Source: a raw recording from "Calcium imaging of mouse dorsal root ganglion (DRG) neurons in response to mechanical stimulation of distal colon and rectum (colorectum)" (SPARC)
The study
The authors record colorectal sensory neurons in thoracolumbar and lumbosacral DRGs, kept ex vivo and still connected to the colorectum, during mechanical stimulation and then chemical stimuli, to map where responsive neurons lie.

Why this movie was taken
It is one of many recordings made across ganglia and mice, not chosen for its content. It shows the T13 DRG of a male, 20 weeks old, zymosan group (not explained in the record). VGLUT2 sensory neurons express GCaMP6f, brighter when calcium rises. The stimulus, read from the file name, is probably graded colorectal distension (15 to 60 mmHg); onset times are not recorded. Only a small share of a ganglion's neurons serve the colon. Top: widefield fluorescence, reduced in size. Bottom: same field, aligned, each spot's rise over baseline relative to its surroundings (black none, white 4%), lightly smoothed; it hides field-wide changes, and movement, focus shifts or debris can light it up; rings or crescents during shifts are probably dust. 175 frames, one in 12 kept, span about 35 s (timed from this mouse's other recordings); brief events can be missed. Scale unknown.

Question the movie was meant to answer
Do any neurons in this ganglion change their calcium signal during the recording, and if so where and when?

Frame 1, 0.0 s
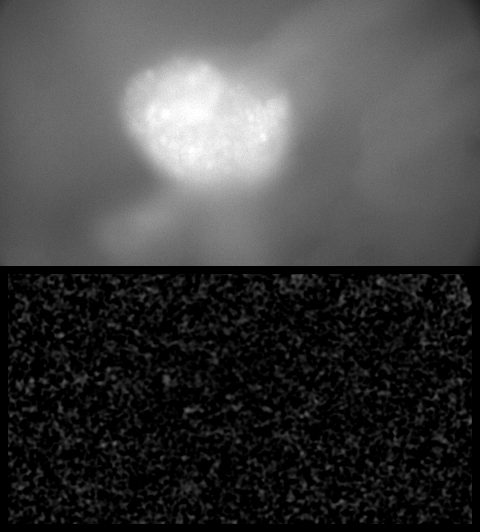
The T13 ganglion looks quiet, though one soma may already hold slightly raised calcium. It holds the cell bodies of spinal sensory neurons, and those expressing VGLUT2, the glutamate transporter of most DRG neurons, carry GCaMP6f. They make the ganglion a glowing mass studded with brighter round spots, probably superficial somata. Steady brightness reflects indicator level and thickness of tissue as well as resting calcium, so a bright soma is not necessarily an active one. The dim bands leaving the ganglion on opposite sides are probably the spinal nerve and dorsal root, out of focus.

Each neuron sends one axon branch to the periphery and another to the spinal cord. In colonic afferents, wall stretch is known to open mechanically gated channels in the endings. Spikes then travel past the ganglion and invade the soma, where voltage-gated channels admit calcium. GCaMP6f reports this as a fast rise and a decay over about a second or less after brief firing, longer if firing persists. Distension, probably the stimulus here, should therefore light up only the few colon-serving cells.

The change map shows similar speckle inside and outside the ganglion. Of two slightly stronger patches within it, one is a flat streak and the other lies on a bright soma at the left; the second could be calcium already above that cell's baseline, but a single frame cannot show it.

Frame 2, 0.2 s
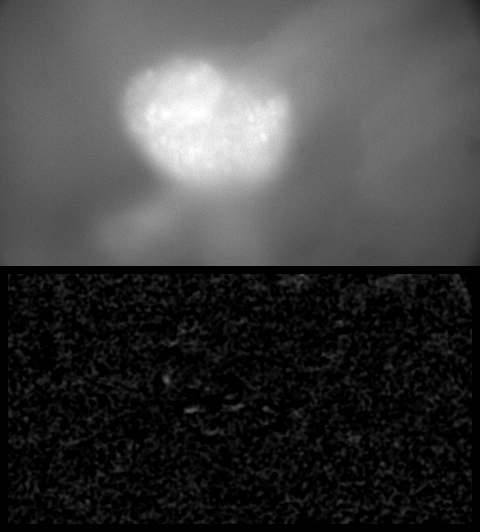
Most of the ganglion still shows no neuronal response; the tissue has more likely shifted very slightly. Several faint marks now stand out inside it, including the two weak patches noted at the start, but most are short, flat streaks running the same way, and one lies just beneath a bright soma. A soma filling with calcium should brighten as a rounded spot the size of the cell. Parallel slivers appearing together fit bright cell bodies moved a fraction of their width, or a small change of focus, so that their edges fall on previously dimmer tissue.

The more compact mark lies on one of the bright somata at the left and is the least streak-like. The soma does not brighten between the two frames, so nothing has just switched on, but a calcium level already raised when recording began would look the same. If so, the mark should stay on the soma and fade as that cell dims, while its neighbours stay unchanged.

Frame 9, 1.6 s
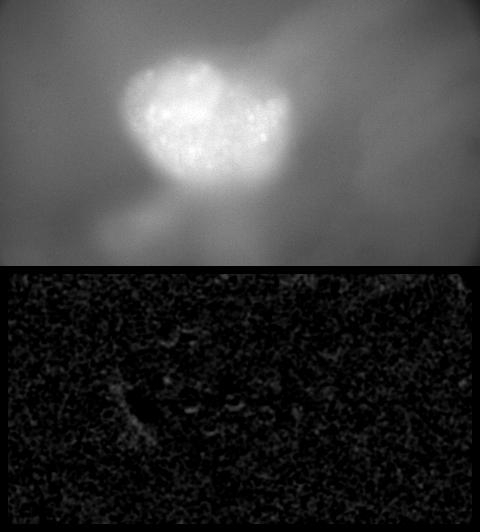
Something dim begins to pass over the lower left of the ganglion, and still no neuron shows a new calcium rise. From about 1.2 s a dark patch enters at the lower left border, with a faint glow just outside it that reaches farther around the margin by 1.6 s. Firing neurons would give separate soma-sized spots that brighten, whereas this is one continuous area of loss covering many cells. The tissue beneath does not measurably move, so tilt or stretch of the ganglion is unlikely. A translucent object drifting in the bath could do both, blocking light from the somata and scattering some of it outward over the darker surround. Nothing here marks a distension onset.

The compact mark stays on its bright soma without growing, so no new firing has begun there, though a steadily raised calcium level remains possible. The flat streaks, which I attributed to soma edges, now include curved crescents, so some are probably dust displaced by the alignment.

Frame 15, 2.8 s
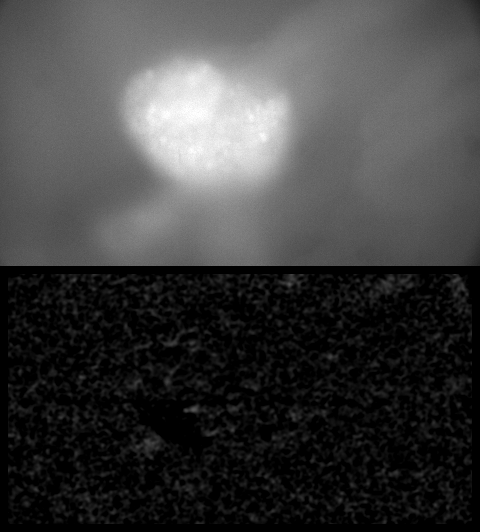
The ganglion still shows no new calcium response; something dim is drifting across it, shading the neurons beneath. The dark patch moves inward from the lower left border and enlarges, crossing many cell bodies as one continuous area. Falling calcium would instead dim separate somata in place, and I know of no signal that would sweep across sensory neurons this way, since they lack synapses with one another in the ganglion. A fine dark line among the lower somata stays fixed and is not the moving object.

The adjoining border brightens by about 1% in the direct view, most strongly around 1.8 s, so the glow is not only a matter of comparison with shaded tissue. A translucent object scattering light from the ganglion over the dimmer surround would explain it, and it fades as the patch moves inward.

The compact mark weakens while the shadow is close by, so its fading may not reflect that soma's calcium. One flat streak persists at the patch's edge, probably not firing. Weak responses under the shadow could be missed.

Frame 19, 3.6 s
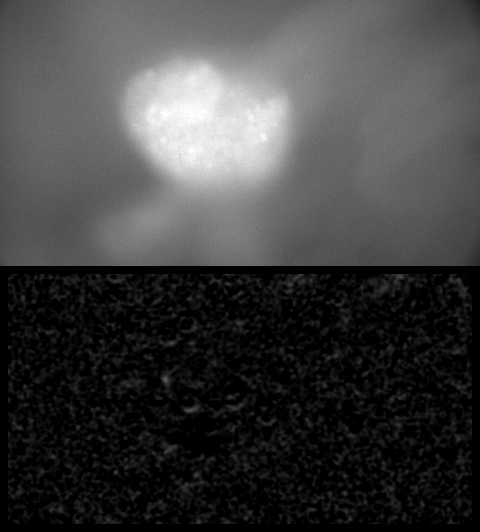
The neurons that were dimmed are returning toward their earlier signal as the shadow moves off them, and no new calcium response is clear. The dark patch shrinks and weakens from its outer side while its remainder shifts deeper into the lower ganglion, and the glow at the border fades with it. Recovery in the order of passage, across many cell bodies at once, supports something drifting over the tissue rather than calcium falling in individual neurons.

The compact spot on one bright soma strengthens again by 3.2 s and persists to 3.6 s, and the soma itself regains a little brightness, by less than half a percent. That returns it to its level at the start rather than above it. Either the shadow had disturbed the measurement, or this neuron holds a raised calcium level with small fluctuations, which would need continuing spikes. Nearby streaks sharpen over the same interval into crescents curving the same way, so slight displacement could still contribute.

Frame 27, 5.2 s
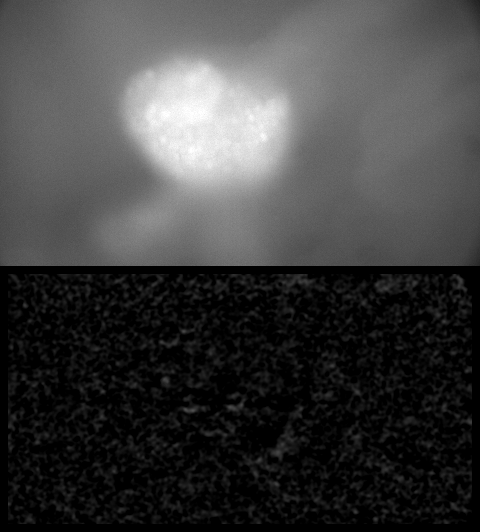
The neurons still show no new calcium response; the shadow has moved on, dimming somata toward the lower right border while those it covered earlier recover. By 4.4 s a faint glow appears in the map along that border, is clearest around 4.6 to 5.0 s, and remains at 5.2 s with the dark patch just inside it. Here the border does not brighten in the direct view while the patch inside darkens by about 1%, so this glow comes from comparison with the shaded tissue. A single dim object crossing within about 4 s, probably drifting in the bath, explains both better than neurons changing calcium or an edge stretching twice.

The compact spot holds on its bright soma with little loss, and the soma keeps its brightness, while the crescents persist as well. A steadily raised calcium level in that one neuron, sustained by continuing spikes, is therefore as good an explanation as displacement, but its steadiness leaves it unproven.

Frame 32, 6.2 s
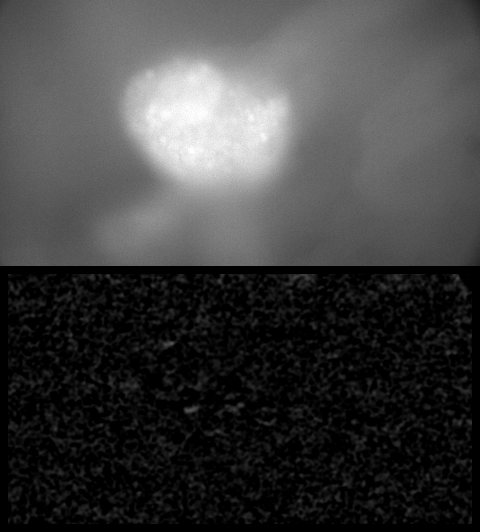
The shadow has now left the ganglion, and the neurons it dimmed are back near baseline without any new calcium response. The glow along the lower right border holds until 5.4 s, fades at 5.6 s and is lost in the speckle by about 5.8 to 6.0 s, together with the dark patch beside it. Border glow and shading disappearing together is what a passing object predicts. Lasting neuronal activity or a permanently deformed edge would have left a signal behind.

The compact spot on the bright soma fades after 5.2 s, and the soma itself dims slightly over the same second. A small fall of calcium in that neuron fits, since other bright somata keep their level, but the change is close to the noise.

What remains are the short flat marks, one in the upper ganglion and others across its middle. They keep their sliver shape as some sharpen slightly, so residual displacement of soma edges or dust is likelier than firing. With the shadow gone, a response in the lower neurons should be easier to detect.

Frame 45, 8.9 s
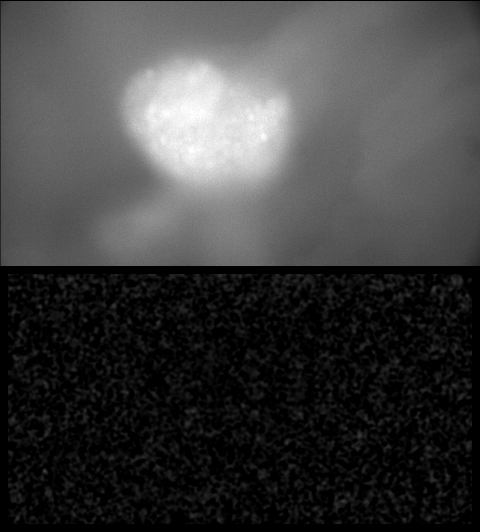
The ganglion is otherwise quiet, but one bright soma at the left is losing brightness, probably because its calcium is falling. Its compact spot returns at about 7.2 to 8.0 s, then weakens, and the soma dims in the direct view from about 8.2 s while other bright somata keep theirs. Fewer spikes, with clearance overtaking entry, would do this. A change of focus should have dimmed its neighbours too.

The flat marks across the middle behave differently. They persist through about 7.0 s, change outline around 7.6 s as a thin curved line appears in the upper ganglion, then weaken at 8.0 to 8.4 s and are nearly gone by 8.9 s. Slivers that change shape and disappear nearly together fit bright somata, or dust, coming back into register with their baseline positions. A narrow blank margin along the edge of the field at 8.9 s suggests that the alignment correction has just changed.

The lower neurons stay at baseline now that the shadow has gone. Either no effective distension has begun, or no colon-serving neuron in view has newly fired enough to detect.

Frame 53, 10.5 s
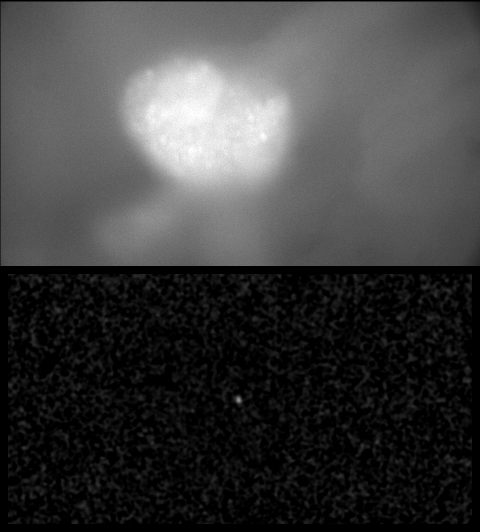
One neuron in the middle of the ganglion now shows the first clear calcium rise. It emerges at about 9.7 to 10.1 s as a single compact, rounded spot, and is brighter at 10.5 s. It is about the size of the small bright somata nearby, stays in place, and has none of the parallel slivers or crescents that accompanied earlier shifts, so movement is an unlikely cause. A bright particle settling there remains possible.

Spikes have probably invaded this soma and opened voltage-gated calcium channels. The continued climb suggests several spikes rather than one, though sampling is coarse. The cell rises only about 3% above the surrounding glow, so it hardly changes in the direct view.

Over the same interval the bright soma at the left keeps dimming until about 10.3 s, so its own calcium is probably falling as the new cell starts.

A single new responder fits the sparse colonic supply and could mark distension reaching its threshold, but spontaneous firing would look the same. Decay in place would strengthen the case for calcium.

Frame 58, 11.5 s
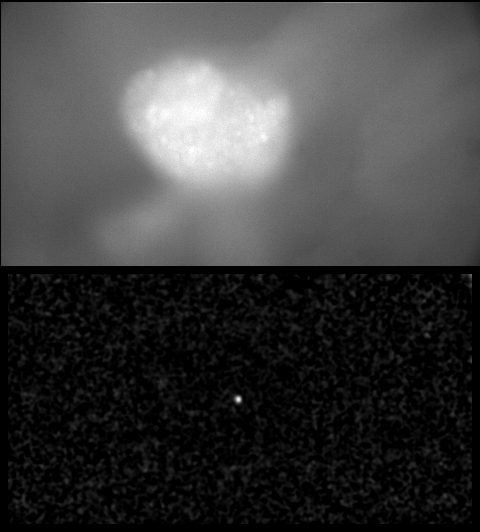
The same neuron in the middle of the ganglion is still active and has probably fired again, because its calcium signal has neither decayed nor moved. The spot holds roughly level from 10.5 to about 11.3 s, then climbs and is clearly brightest at 11.5 s. A single brief burst near 10 s should have been fading by now, so calcium is probably still entering with repeated spikes faster than pumps and buffers clear it. A settled particle could also stay put, but the later climb fits renewed firing better. Decay, the test I set, has yet to be seen.

A second neuron, to its left, shows a brief small rise of about 1% at 10.7 to 10.9 s that is mostly gone by 11.1 s. It is compact, stands above the noise in two successive frames and fades at once, as expected of one or a few spikes. It is too short to have been called sustained firing.

Most neurons stay at baseline. Sustained firing in one cell would suit a slowly adapting colonic afferent under maintained distension, but ongoing spontaneous discharge remains possible.

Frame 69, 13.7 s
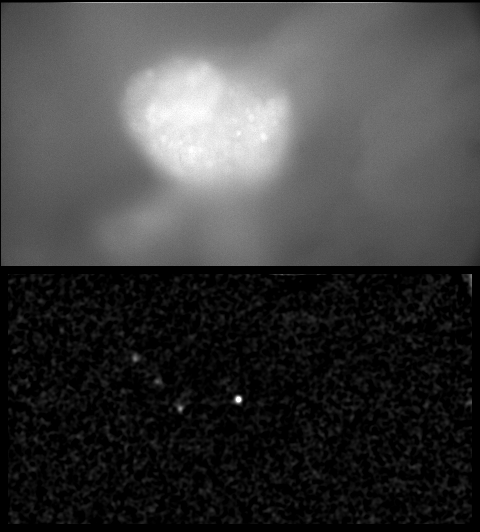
The middle neuron fires harder and then holds its calcium high, while up to three more neurons toward the left of the ganglion join it. Its signal reaches the top of the map's scale by about 12.1 s, and the soma now visibly brightens in the direct view, levelling off about 8% above its surroundings until 13.3 s. A climb of more than 2 s followed by a plateau suggests that entry with repeated spikes has come into balance with clearance.

A faint spot among the bright somata emerges by about 11.7 s, persists and slowly strengthens. A second, nearer the upper left border, appears at about 13.1 s. The third, at 13.7 s, is the neuron to the left of the middle cell that rose briefly near 10.8 s, now starting again. These staggered onsets fit separate cells better than one shift, and somata at rest show no matching change.

Rising distension recruiting afferents with different thresholds would produce this sequence, but without pressure timing that remains a guess. Decay of the middle cell has still not been seen.

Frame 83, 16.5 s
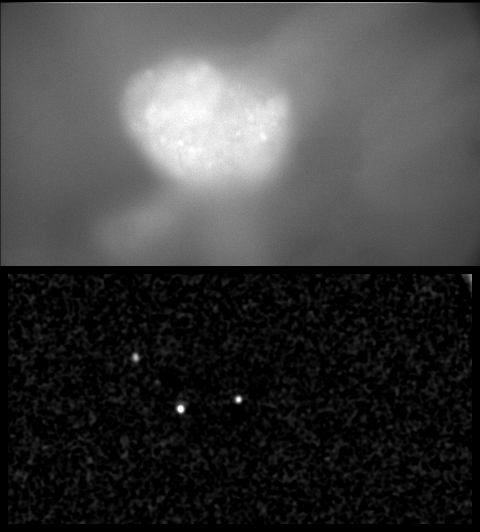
The neurons are now clearly active on separate schedules, and the first responder is recovering. In the direct view the middle neuron slips at about 14.1 to 14.5 s, regains some signal by about 15.3 s, then weakens in place by 16.1 to 16.5 s; the map's ceiling hides part of this. Such a decay makes calcium a much better explanation than a settled particle. Its firing has probably slowed, letting pumps and buffers overtake entry.

Meanwhile the neuron to its left climbs in two steps, near 13.9 and 16.1 s, and its soma now stands out directly. The cell near the upper left border fires in two bouts, peaking near 14.3 s, losing about half its rise by 15.1 s and peaking again at 15.7 s. The fuzzier spot between those two strengthens until about 15 s and is faint by 16.5 s. The bright soma just beside it dims from 15 s to its lowest level so far, so that cell's calcium is falling too.

Shift or refocusing would hardly raise one cell while others fall. Afferents differing in threshold and adaptation could do this, but spontaneous bursts remain possible.

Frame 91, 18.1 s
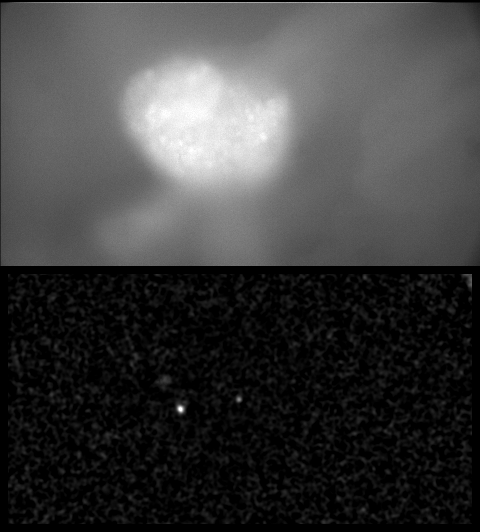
One bright soma switches on abruptly while the three compact neurons already active recover, each in place and at its own pace. The cell near the upper left border fades first, nearing the speckle by about 18 s, and the middle neuron declines steadily to a faint spot by 18.1 s. The neuron to its left dims from 16.5 s to about 17.9 s and then levels off. Their firing has probably slowed or stopped, so pumps and buffers are clearing calcium faster than it enters.

Against this, the bright soma beside the earlier fuzzy spot, which had been dimming and lay dark in the map around 17 s, brightens by more than 2% within about a second from 17.3 s. It is plainly brighter in the direct view by 18.1 s, while resting somata and overall sharpness do not change. A shift or refocus would not single out one cell, so a burst of spikes admitting calcium is much the likeliest cause. The map shows it only as a faint diffuse patch because its baseline was already high.

Opposite changes in neighbouring cells make one common time course, such as pressure simply falling, less likely.

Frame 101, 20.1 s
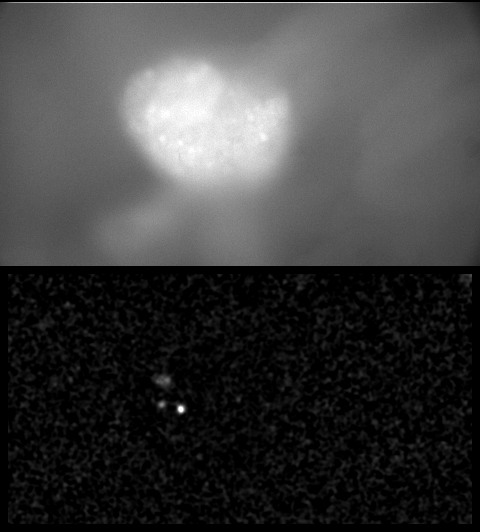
The left neuron fires again, the bright soma above it stays switched on, and at least one neighbour joins them as the middle neuron approaches baseline. The left cell strengthens from about 18.3 s, peaks near 18.9 s and then slips slightly while remaining strong, so calcium entry briefly outran clearance once more. The middle neuron fades to a trace by 20.1 s. My idea that all three were recovering together, perhaps as pressure fell, is therefore weakened.

A soma just left of the active cell creeps up from about 18.5 s and then steps up between 19.5 and 20.1 s, brightening in the direct view, so its calcium has risen. The bright soma holds its new level for the whole interval, as continuing spikes would maintain it. At 20.1 s a second signal starts on its left flank, where the fuzzy spot lay earlier, so two neighbouring cells probably make up this patch. Resting somata keep their sharpness, which argues against refocusing.

Renewed or rising distension could recruit such a group, but independent spontaneous firing remains possible.

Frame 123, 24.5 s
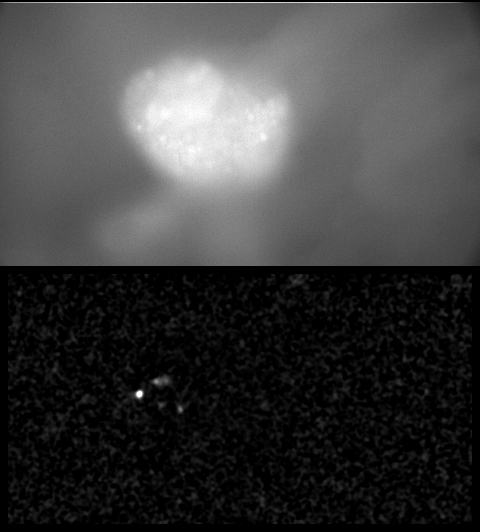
A neuron at the left edge of the ganglion is now probably firing strongly, just as the left neuron that had reactivated recovers. The newcomer is faint at 22.9 to 23.1 s, stronger at 23.7 s and at the map's ceiling by 24.5 s, when its soma stands out directly where none did at 20.1 s. A climb over more than a second suggests repeated spikes loading calcium, though a settled particle stays possible until it decays.

The left neuron holds until about 21.7 s, fades to a weak spot by 23.3 s, then rises briefly again at 24.1 s. The cell beside it dips at 21.7 s, returns fully at 22.5 to 23.3 s and declines, as two bursts would produce. The bright soma stays high. The smaller cell on its flank peaks at 20.9 s, fades by 23.7 s and steps up again at 24.1 s, so the two lobes are separate neurons rather than an effect of focus.

Such a handover argues against movement and against one shared time course. The left neuron and the smaller flank cell do step up together at 24.1 s, which may be coincidence. Distension and spontaneous firing remain indistinguishable.

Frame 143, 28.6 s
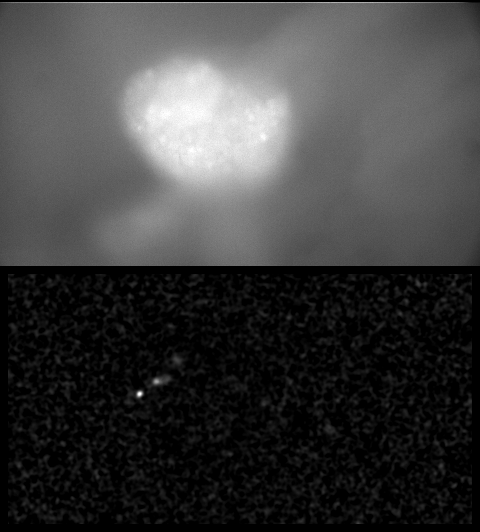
The neuron at the left edge of the ganglion sustains its calcium signal for almost 3 s and then begins to recover. It peaks about 10% above its surroundings near 25 s, dips and rises again at about 27.0 s, all hidden by the map's ceiling, then dims in place by 28.0 and 28.6 s. Two peaks followed by decay make a settled particle unlikely. Repeated bursts probably kept calcium entering until firing slowed and clearance overtook it.

The left neuron and the cell beside it sink to or near the speckle by about 26 s. The bright soma dims a little from about 25.7 s but stays raised, while the smaller cell on its flank holds steady and compact. Activity lasting this long would need continued firing, and resting somata show no change of focus to explain it.

A diffuse spot higher in the ganglion emerges at about 27.0 s and strengthens by 28.6 s. It is wider than the compact responders, as a soma out of the focal plane would be.

Unequal durations suit afferents that adapt differently to distension, or independent spontaneous bursts.

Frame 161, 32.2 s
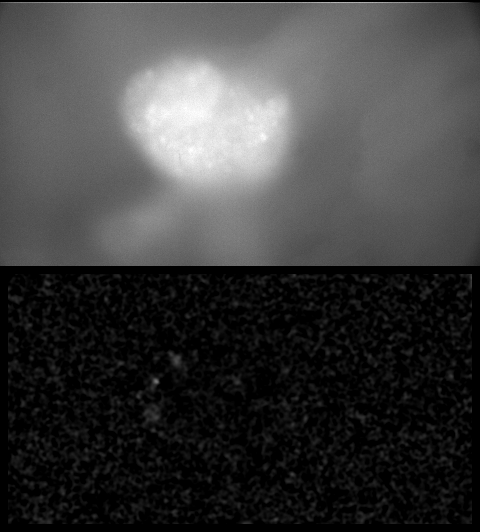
The neuron at the left edge of the ganglion finishes its recovery while two broader, weaker signals persist, probably from deeper neurons. The edge cell fades in place from 28.6 s, is faint by 30.4 s and is near the speckle by about 31.0 s; its soma no longer stands out directly. Its signal had halved in about 1.6 s, slower than after a single brief burst, so a large calcium load or a few late spikes probably prolonged it.

The bright soma dims steadily from about 29 s and leaves the map by about 30 s, while the smaller cell on its flank stays compact but weakens. Their separate courses confirm two cells.

The higher diffuse spot persists and strengthens slightly. Another patch, below the edge cell, emerges at 29.0 to 29.8 s and remains at 32.2 s. Both are wider than the compact responders. Refocusing is unlikely, because resting somata keep their sharpness. In a recording of this ganglion focused on another plane, the higher site is active and as small as the compact somata here, so it is very probably a neuron lying out of focus. The lower patch is less certain.

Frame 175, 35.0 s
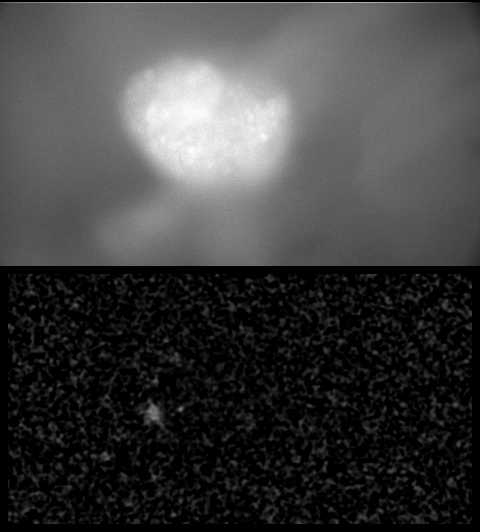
A neuron below the recovered edge cell, probably lying deeper, is now likely to be firing, while other active sites subside. Its broad patch rises mainly between 32.6 and 33.2 s, strengthens to about 34.0 to 34.6 s and persists at 35.0 s, suggesting repeated spikes. Its width and the lack of a distinct brightened soma fit light scattered by overlying tissue. The higher spot becomes rounder at 32.6 s, then fades from about 34.6 s, the smaller flank cell weakens, and the bright soma continues to dim. These opposite courses argue against refocusing, though the recording ends before the lower patch decays.

A speck beside the patch at 34.8 and 35.0 s lies exactly on the left neuron and rises in two successive frames, so that cell is probably firing again as the recording ends.

Calcium therefore does change during this recording: four compact neurons, one central and three toward the left, showed strong rises and recoveries, and the left neuron's neighbour, the bright soma and its flank cell clear but smaller ones, with two broader sites probably deeper neurons. Their staggered timing fits distension-recruited afferents or spontaneous firing; without pressure timing, neither can be assigned.

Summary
The T13 ganglion holds the cell bodies of spinal sensory neurons. Spikes from the periphery invade these somata, open voltage-gated calcium channels and brighten GCaMP6f; pumps and buffers then restore baseline. Most neurons stayed quiet throughout. The flat streaks before about 9 s were slight displacement or dust, and a shadow, probably drifting debris, crossed from about 1 to 6 s. One bright soma at the left was different: it began with raised calcium, dimmed from about 8 s to its lowest near 17 s, switched back on within a second and dimmed again from about 29 s.

A central neuron rose from about 9.7 s, climbed for over 2 s and recovered by about 20 s. A neuron to its left gave a brief rise at 10.8 s, climbed from 13.7 s, partly recovered, peaked again near 18.9 s, was quiet by about 26 s and rose once more at 34.8 s. A cell near the upper left border was active from about 13 to 18 s, and one at the left edge from about 23 to 31 s. Such slow rises suggest repeated spiking. The left neuron's neighbour (about 19 to 26 s) and a small cell beside the bright soma (from about 11.5 s, in three bouts) gave smaller rises. Two broader sites, active from about 27 and 29 s, are probably deeper neurons.

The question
Yes: at least seven neurons changed their calcium signal, one central and six toward the left, at staggered times. The movie answers this clearly for four strong cells, because compact signals rose and fell in place independently. Key frames are 11.5 s (central), 16.5 s (central falling while the left neuron peaks), 20.1 s (left neuron, neighbour and bright soma) and 24.5 s (left edge).

The bright soma, its flank cell and the neighbour are weaker but also secure: they change several times more than resting somata do, and focus stays constant. The broader sites are probable. The higher one shrinks to the size of a compact soma in a recording of this ganglion at another focus. The cause, distension or spontaneous firing, is not shown.

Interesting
1. The left neuron fired in several bouts, from the brief rise at 10.8 s to the one beginning at 34.8 s. It also fired during mucosal shear in another recording of this ganglion, where the two broader sites were active too, whereas the central, upper left and edge cells were not visibly active. In lumbosacral ganglia, muscular afferents respond to distension only and muscular-mucosal ones to both [PMC6513768], so these could be different classes; ongoing activity of some cells regardless of stimulus is equally possible. In inflamed tissue such activity can arise at the nerve endings [PMC11017743]. Confidence is high for the bouts, low for the classes. Repeated trials with logged pressure, then with the nerve blocked, would separate these.

2. Active periods differed in length, from about 5 s near the upper left border to about 8–10 s in others, and the signals halved in about 1 s there, 1.6 s at the edge and 2 s in the centre. This could reflect different adaptation, or only different calcium loads and clearance. The difference is fairly sure, its cause not. Repeated fixed pressure steps with soma spike recordings would test it.

3. Several responders lay close together. In mice, colonic inflammation increases gap-junction coupling between satellite glia around different neurons [PMC4602093]. However, across the active cells here calcium steps coincided no more often than chance, despite a few shared moments such as 24.1 s, so nothing in this movie supports coupling. With frames 0.2 s apart and one recording, it is not excluded. Stimulating one soma, with and without a gap-junction blocker, would test it.

